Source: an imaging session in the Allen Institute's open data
# Visual cortex working around a silent pocket, in a sprinting mouse

Part of this piece of visual cortex has gone silent. About 200 µm below the surface, a patch some 300 µm wide holds small bright bodies where working neurons should be, and almost none of them responds to gratings. It looks like a lesion. Yet the neurons roughly 100 µm above it report the direction of a moving pattern nearly as well as their neighbours do.

The living circuit has surprises of its own. It is more active for a faint grating than for a bold one, and a fast grating makes it quieter than a blank screen does. Its neurons respond about three times as strongly to their preferred direction while the mouse sprints, which this mouse did several hundred times in an hour.

## The circuit and the experiment

The upper layers of primary visual cortex (V1) contain excitatory pyramidal cells, many selective for orientation and direction of motion, among a minority of inhibitory cells. Two inhibitory types matter for what follows: somatostatin (SST) cells inhibit pyramidal cells, and VIP cells inhibit SST cells. This seven-month-old female mouse carried the calcium indicator jGCaMP8s, concentrated in cell bodies, in excitatory and inhibitory neurons alike. The recording cannot tell the types apart, so every cell-type mechanism below is an inference.

Eight planes, each 400 µm square, were imaged about 11 times a second at nominal depths of 37 to 258 µm. The head-fixed mouse stood on a running disc and had no task. Gratings drifted in eight directions for 2 s, separated by 1 s of grey, over 1,120 trials including 28 blanks. Blocks varying contrast (5–80%, drifting at 1 Hz) alternated with blocks varying drift rate (1–15 Hz, at 80% contrast), with six minutes of grey halfway. The gratings appeared 1.0 s before their logged times, and the cortex responded about 50 ms after they appeared.

Counting cells seen in two planes only once, there were about 2,700 cell bodies, of which 2,068 had clearly measurable activity. These are the "active neurons" below. Of them, 94% responded (81% of all cell bodies), meaning that their activity depended on the stimulus more than it did with the trial order shifted. The median tuned cell had an orientation selectivity of 0.88 on a scale from 0 to 1. Response sizes are percentage changes in fluorescence from the preceding grey; even blank trials gave about +1%.

## A silent pocket and the neurons above it

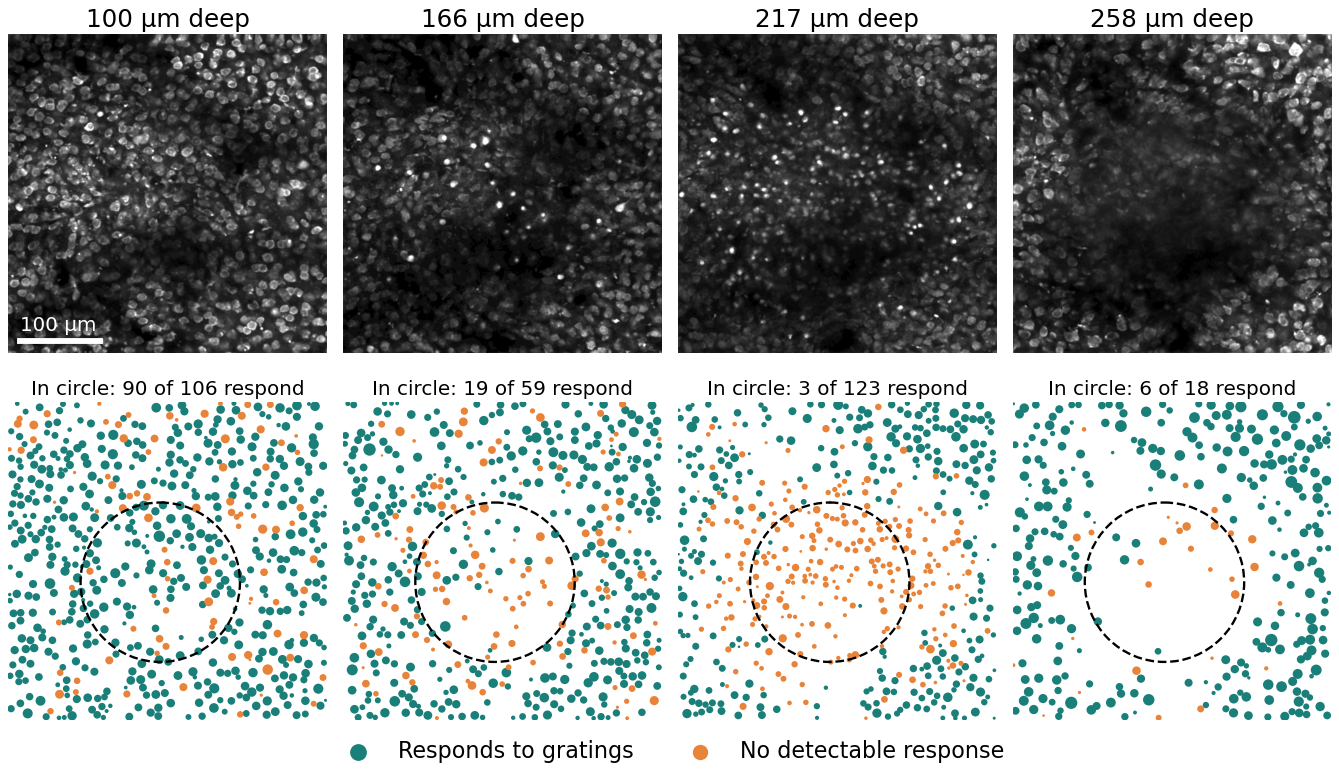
**1. A patch of cortex about 300 by 350 µm has stopped working.** The upper row shows the tissue at four depths, and the lower row marks which bodies responded. At 100 µm, neurons look like the usual rings, a bright cytoplasm around a dark nucleus. At 217 µm the centre of the field holds solid dots, with a median cross-section of 43 µm² against 66 µm² at the edge of the same plane. Only 3 of the 123 bodies within 100 µm of the centre passed the response test, close to chance. Beyond 170 µm from the centre, 234 of 274 did (85%). None of the central bodies reached the threshold for being active.

The pocket has a dome-shaped top. The responding share in the centre was 85% at a depth of 100 µm, 70% at 142 µm, about 30% at 160–166 µm and 2% at 217 µm. At 258 µm the centre was nearly empty of recognisable cells, while 98% of those around the edge responded. The floor of the pocket was not reached.

A shadow from a surface vessel would make cells dim and hard to read, but these bodies are as bright as the working cells around them. Among the brightest bodies at 217 µm, 2% responded in the centre and 76% at the edge.

Shrunken, filled and silent cell bodies are most simply read as dead or dying neurons, or their remains. No histology was available to confirm this, and the cause is a guess. The pocket lies within about 30 µm of the middle of the imaged field, which raises the suspicion of injury from earlier imaging. Sustained infrared illumination is known to be able to heat and kill cortical cells (Podgorski and Ranganathan, 2016). A small blocked vessel is another candidate.

**2. Neurons directly above the pocket remain well tuned.** At depths of 37–100 µm, 81% of 197 cells over the core responded, against 86% of 467 cells at the edge of the field. Among tuned cells, the median best response was 19% against 22%, and orientation selectivity was 0.86 against 0.85. Neither difference was significant, and responses over the core began no later. Groups of 100 cells over the core identified the direction of a strong grating on 79% of held-out trials, against 82% at the edge. Bodies inside the core managed 15%, where guessing gives 12.5%.

The sparing was not complete. Fewer cells over the core had clearly measurable activity (80% against 91%), and the tuned ones followed running a little less closely (median correlation 0.08 against 0.12). The edge cells are also near the injury, so they are not a healthy control.

Still, these neurons do not need working cell bodies immediately beneath them to be selective. The probable reason is that a superficial neuron collects input from a territory wider than the pocket, though axons may also still pass through it unseen. Whether tuning survived the injury or recovered afterwards cannot be told from one day.

## What excites the living circuit, and what quiets it

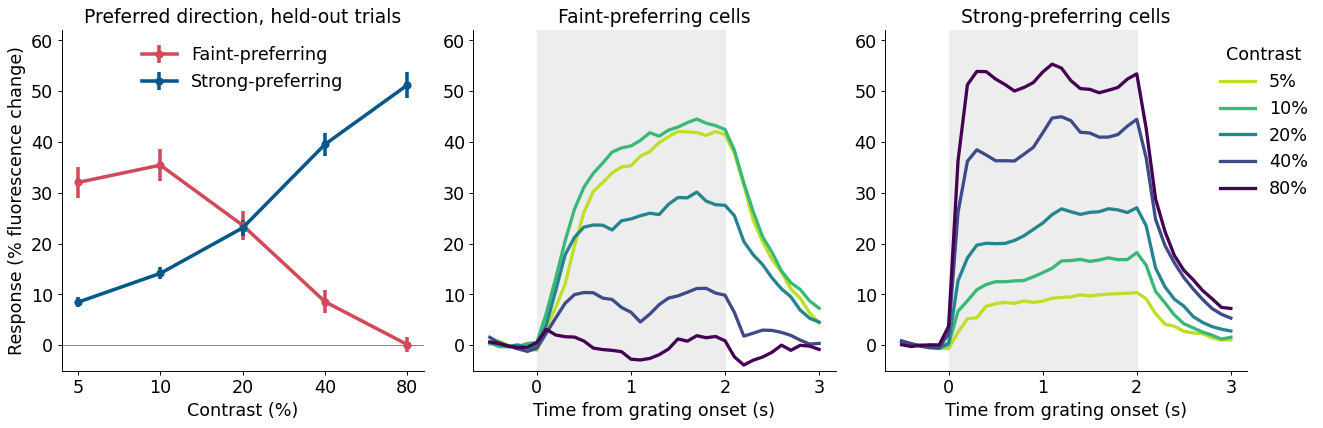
**3. Faint and strong gratings recruit different neurons.** The average neuron responded by 3.0% at 5% contrast, 3.6% at 10% contrast and only 1.7% at 80% contrast. Behind that average lie opposite preferences. At their preferred direction, 230 neurons (11%) were driven significantly more by faint gratings of 5–10% contrast, and 458 (22%) by strong gratings of 40–80%. Shuffled contrasts put fewer than ten cells in each group on average. The groups are the two ends of a continuum, and both occurred at every depth.

The figure shows cells chosen on half the trials and measured on the other half. Faint-preferring cells responded by 35% at 10% contrast and not at all at 80%. Strong-preferring cells climbed from 8% to 51% across the range. The curves cross at 20% contrast.

The two groups also keep different time. Strong-preferring cells reached half their response to a bold grating in about 0.1 s. Faint-preferring cells took 0.3–0.4 s to do so for a faint one, and firing inferred from their calcium signal peaked at about 0.5 s. Weak input explains only part of the delay, because strong-preferring cells answered those same faint gratings in about 0.2 s. During the long grey period, faint-preferring cells were about twice as active as the others. They also leaned towards front-to-back motion (assuming the Institute's usual screen geometry), which 29% preferred, against 20% of all active neurons. The lean persisted, at 26%, when only running trials were counted.

The population therefore sees faint patterns very well. It identified direction on 94% of held-out trials at 5% contrast and 100% at 80%. The two patterns of activity were only partly alike (correlation 0.45 after allowing for noise), though they shared enough for a readout built on strong gratings to get 88% of the faintest ones right.

Millman and colleagues (2020) found that VIP cells prefer faint front-to-back motion, that SST cells prefer high contrast, and that many superficial pyramidal cells prefer low contrast. They too placed the changeover near 20%. This suggests a mechanism: under weak input, SST inhibition is low and local excitation can build slowly, whereas strong input recruits inhibition that shuts the same cells down. The faint-preferring group probably mixes VIP cells with the pyramidal cells they release.

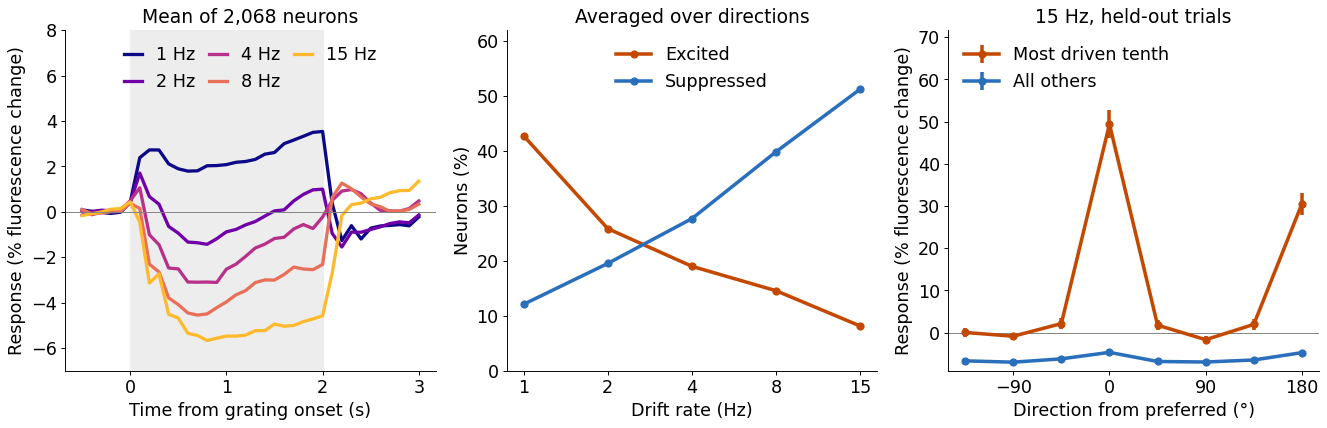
**4. Fast gratings suppress half the population.** At 1 Hz, a strong grating excited 43% of neurons and suppressed 12%, averaged over directions. The balance reversed between 2 and 4 Hz. At 15 Hz, 8% were excited and 51% suppressed. Activity fell within 0.2 s, stayed down for the whole grating and recovered within about 0.2 s of its end. Inferred firing dropped to roughly 40% of its level just before the grating.

The cortex had not simply lost sight of the pattern. The most strongly driven tenth of neurons responded by 49% at their preferred direction and hardly at all 45° away. The other nine tenths were, on average, suppressed at every direction, including their best. Direction could still be read correctly on nearly every held-out 15 Hz trial. A fast grating is thus represented by a few sharply tuned cells against a quietened background.

The suppression is neural. It appeared during both running and standing, and it cannot be a general dimming of the tissue: raw fluorescence fell by 5.1% in active neurons and 0.2% in the pocket's silent bodies.

A plausible mechanism is that fast input still drives inhibitory cells after most pyramidal cells have ceased to follow it. One observation sits badly with this: the large excited class one might hope to see is missing, and the most strongly excited cells were sharply tuned, unlike typical interneurons. Either the inhibitory cells responsible are few or poorly reported by calcium, or fast gratings also withdraw ongoing excitation arriving from elsewhere.

## Sprinting, and what the silent bodies reveal

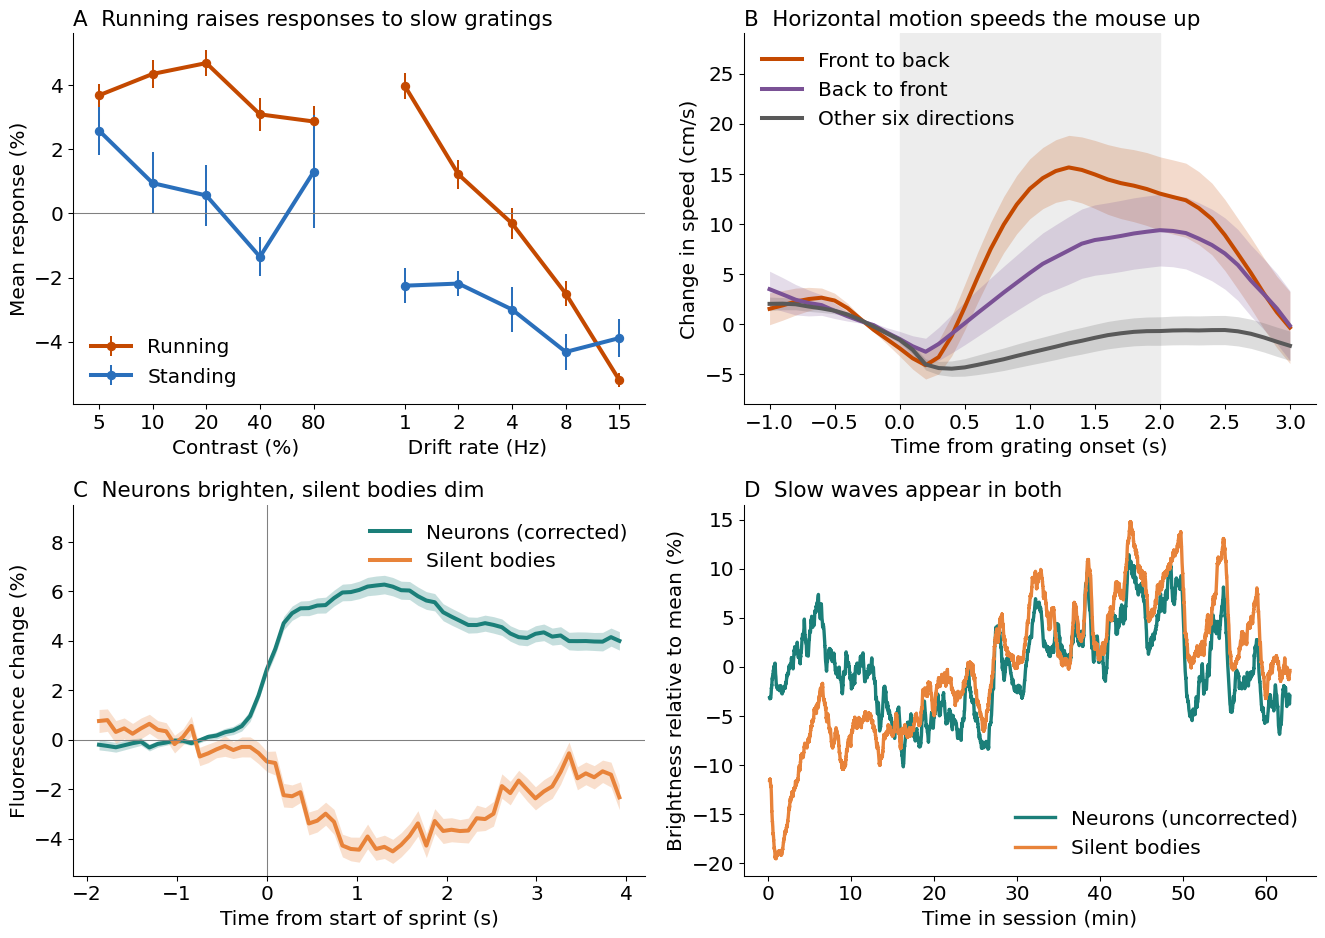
**5. Running triples preferred responses, and the gratings in turn change the running.** The mouse ran for 69% of the session at a median of 67 cm/s, covering about 1.6 km. It did so in some 370 bouts with a median length of 5.7 s, separated by pauses of about 2.3 s. It never stood for longer than 14 s. Standing here therefore means a brief halt in a very active animal, and probably not drowsiness.

Even these halts changed the cortex. The response to a cell's preferred direction averaged 18% during running and 6% during standing, for matched stimuli. A strong 1 Hz grating raised the population mean by 3.5% during running and, pooled over blocks, not at all during standing. Running gave no protection against suppression at 15 Hz (panel A).

Activity began to climb 0.1–0.2 s before the disc moved and had nearly finished rising 0.3 s into a sprint, when the mouse had reached only half speed (panel C). That suggests a signal tied to starting to move, more than a readout of speed. It was weaker with nothing to see: sprints raised mean activity by 2.5% during the long grey period, against 6.6% during grating blocks. In six-minute stretches of gratings, 31–42% of neurons rose with running and about 5% fell. In the six minutes of grey the split was nearly even, 20% against 17%, and the median cell's correlation with speed dropped from 0.10 to zero. That period held only about a minute of standing, so the comparison is rough.

Amplification by locomotion is well established (Niell and Stryker, 2010). Release from inhibition through VIP cells is one proposed cause, but it cannot be the whole account, since SST cells also become more active with running during visual stimulation (Pakan and colleagues, 2016). Without pupil measurements, movement and fast changes in arousal cannot be separated here.

The influence also ran from screen to legs (panel B). Front-to-back motion sped the mouse up by 14 cm/s and back-to-front motion by 7 cm/s, while the other six directions slowed it by 2 cm/s on average. A running mouse halted during 16% of front-to-back gratings and 34% of vertical or oblique ones. The front-to-back effect appeared in all four blocks, though weakly in one. Front-to-back flow is what forward running normally produces, so the guess is that it sustains the gait. Nothing here shows that V1 is responsible. It does mean that part of a neuron's apparent direction preference can come by way of the animal's behaviour.

**6. The tissue's brightness changes even where nothing seems to fire.** The 178 silent bodies in and around the core act as an accidental reference light inside the brain. About 1.3 s after a sprint began they had dimmed by 2%, or up to 4% with the surrounding tissue's glow subtracted, as in panel C. They dimmed by about 3% some 1.4 s into a strong, slow grating. The brightest bodies lost the most light at the start of a sprint, as expected if something were shading them all.

The delay fits blood vessels dilating and absorbing light. Yogesh and colleagues (2025) found that gratings likewise dim a calcium-insensitive fluorescent protein in V1, and linked such signals to vessel size. Their cells brightened slightly at the onset of running, however, the opposite of these. Movement of the brain may contribute to the dip in this fast mouse.

After an unexplained deeper dip in the first five minutes, the silent bodies drifted between 10% below and 13% above their mean brightness in waves lasting minutes (panel D). The active neurons' raw fluorescence followed these waves with a correlation of 0.76. What looks like a slow change in firing is therefore probably largely optical, whether its source is blood or the microscope. Response sizes in this account have that shared brightness change removed. The contrast and drift-rate effects were also present with it left in.

## Shared activity and change over time

**7. Neighbours and like-tuned neurons fluctuate together, faint-preferring cells most of all.** The strongest shared fluctuation accounted for 10% of trial-to-trial variance and tracked running (correlation 0.69). Discounting running and slow drift lowered the average correlation between pairs of cells from about 0.06 to 0.02. What remained depended on both position and preference. Pairs 30–60 µm apart correlated at 0.04, perhaps partly through shared stray light, and pairs over 300 µm apart at 0.02. Pairs preferring the same direction correlated at 0.05, and those preferring perpendicular directions at 0.02. Among same-direction pairs, two faint-preferring cells correlated at 0.12, two strong-preferring cells at 0.08, and a mixed pair at 0.02.

The same order held during six minutes of grey, at 0.051, 0.018 and 0.006, against about 0.01 for any two cells. Sharing a direction thus counted for much more when cells also shared a contrast preference. This is what partly separate networks of recurrently connected cells would produce, and it fits the slow build-up of the faint-preferring group. Common input could do the same, and that group's greater activity makes its correlations easier to detect.

Few active neurons stood outside all this. Only 122 (6%) showed no dependence on the gratings, and 64% of those rose with running.

**8. The circuit adjusts to recent stimuli but does not tire over the hour.** The identical grating, 80% contrast at 1 Hz, appeared in both kinds of block. Among uniformly strong gratings, it evoked a pattern across neurons like that expected for 65% contrast in the mixed blocks (95% interval 57–70%, interpolating between 40% and 80%). Running speed was nearly the same in the trials compared. The adjustment was partial, since full compensation would have made it resemble the mixed blocks' average of 31%. Tring and colleagues (2024) described such a slide along the population's contrast curve as gain control. Here the blocks also differed in drift rate, so contrast need not be the cause.

Within a strong, slow grating, neurons did appear to adapt. Fluorescence at the preferred direction held steady, but the indicator smooths over time, and inferred firing fell by half or more after an opening burst. Little carried over: activity was no lower when the previous grating had moved the same way. In running trials, preferred responses averaged 20% in both contrast blocks, which began 34 minutes apart, and 14% then 15% in the two drift-rate blocks. Sustained running may help keep responses up, though this mouse offered no long rest for comparison.

## How far this goes

This is one hour in one mouse, in tissue that appears injured. The preference for faint gratings and the amplification by running agree with work in intact cortex, which suggests that the surviving circuit operates in a broadly normal way. The exact proportions, and especially the depth of suppression by fast gratings, could reflect the injury or the animal's unusual exertion. The observation particular to this session is how local the failure is: about 100 µm separates a core where almost nothing responds from neurons that still tell which way the world is moving.

